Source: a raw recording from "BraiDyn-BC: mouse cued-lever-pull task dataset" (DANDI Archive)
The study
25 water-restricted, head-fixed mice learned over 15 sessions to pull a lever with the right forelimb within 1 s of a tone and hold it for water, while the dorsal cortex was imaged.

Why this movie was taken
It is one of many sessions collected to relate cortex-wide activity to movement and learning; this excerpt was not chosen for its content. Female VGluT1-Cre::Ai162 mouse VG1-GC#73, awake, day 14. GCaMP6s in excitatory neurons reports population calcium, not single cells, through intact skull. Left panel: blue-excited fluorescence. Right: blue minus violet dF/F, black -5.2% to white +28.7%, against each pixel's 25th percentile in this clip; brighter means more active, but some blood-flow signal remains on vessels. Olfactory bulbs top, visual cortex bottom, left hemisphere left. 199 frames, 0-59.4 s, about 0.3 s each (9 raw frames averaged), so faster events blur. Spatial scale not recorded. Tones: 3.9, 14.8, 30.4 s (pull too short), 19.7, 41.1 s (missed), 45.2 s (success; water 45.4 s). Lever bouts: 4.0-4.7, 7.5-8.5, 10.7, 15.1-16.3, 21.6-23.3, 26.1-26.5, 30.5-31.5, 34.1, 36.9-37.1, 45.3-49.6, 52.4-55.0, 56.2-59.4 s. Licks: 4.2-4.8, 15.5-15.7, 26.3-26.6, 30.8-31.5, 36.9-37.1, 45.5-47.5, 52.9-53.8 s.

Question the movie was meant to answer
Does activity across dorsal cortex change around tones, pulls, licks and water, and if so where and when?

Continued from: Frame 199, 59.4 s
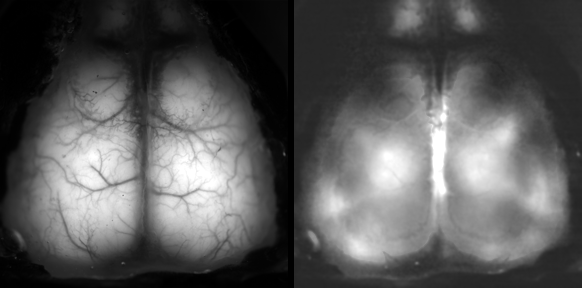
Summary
Excitatory neurons across the mouse's dorsal cortex work as a linked network, switching between a few bilateral patterns within about a second. In the broad movement state, limb and trunk somatosensory cortex fire strongly, usually with frontal and lateral cortex. This state opened the clip (0.0 s), recurred with pull-and-lick events at 4.8, 15.6, 26.4, 31.5, 37.2 and 53.1 s, and accompanied the rewarded pull from 45.6 s. During that lever hold, paired hindlimb or trunk foci stayed at full strength until 50.4 s, too long for GCaMP6s decay alone. Limb-cortex calcium tracks the body-load sensor closely (r = 0.88 over 2 s bins; similarly in two other sessions, one from this mouse). Lick-free bouts varied: central cortex was barely raised at 8.4 s, but whisker, limb and visual areas were active at 22 and 59.4 s. Between movements, medial frontal and lateral cortex sometimes activated without a logged event (13.5, 19.2, 36.0, 43.2 s). Active states usually collapsed steeply, leaving frontal or lateral troughs and sometimes posterior activity (12.3, 38.7 s). Reduced firing probably drives these troughs, with blood volume possibly contributing.

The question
Partly. Activity clearly changes around pulls with licking: calcium rises bilaterally in limb, frontal and anterolateral cortex (4.8, 15.6, 26.4, 31.5, 45.6 s). In the rewarded trial frontal-lateral cortex rises one frame before limb cortex (45.3, then 45.6 s). Uncued bouts reach similar states (21.9, 26.4, 52.5 s), so a tone is not required. The missed tones bring no movement state, only small rises: about 4% across nearly all cortex at 41.4 s, and a patchy limb and anterolateral rise at 20.4-20.7 s. Two trials cannot show whether the tones caused these. Pulling alone does not fix the pattern (weak at 8.4 and 34.2 s). Anterolateral foci disappear after licking stops (53.7 to 54.6 s); right anterolateral cortex averages about 15% during licking and 7% in lick-free bouts, while limb cortex is no lower without licks (19 against 16%). This suggests a mouth contribution, though these bouts also differ in vigour. Water cannot be isolated: there is one reward, with overlapping pull and licks. Residual vessel signal complicates amplitudes.

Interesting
1. Medial frontal and lateral cortex co-activate without logged behaviour (13.5, 19.2, 36.0, 43.2 s), when body load is low. This could be whisking, arousal or an internal network pattern. The recurrence is fairly certain, its cause is not. Face and pupil video, then whisker-nerve block, would test this.

2. Limb somatosensory activity often outlasts frontal activity and lever release (16.8, 27.0, 37.8, 50.4 s). Postural effort or sensory feedback may continue after motor drive ends. I am moderately confident of the order, less of the cause. Limb EMG, paw tracking and faster, hemodynamically controlled imaging could separate these from indicator decay.

3. Visual or retrosplenial cortex sometimes brightens as other areas fall silent (12.3, 27.9, 38.7 s) or with no logged event at all (40.2 s), but not after every bout. This could mark release from movement-related suppression, visual input or spontaneous activity. I am confident of the local rises but unsure of mechanism. Imaging in darkness, with GFP-only controls and electrical recordings, would distinguish visual input, blood-flow artefact and neuronal firing.

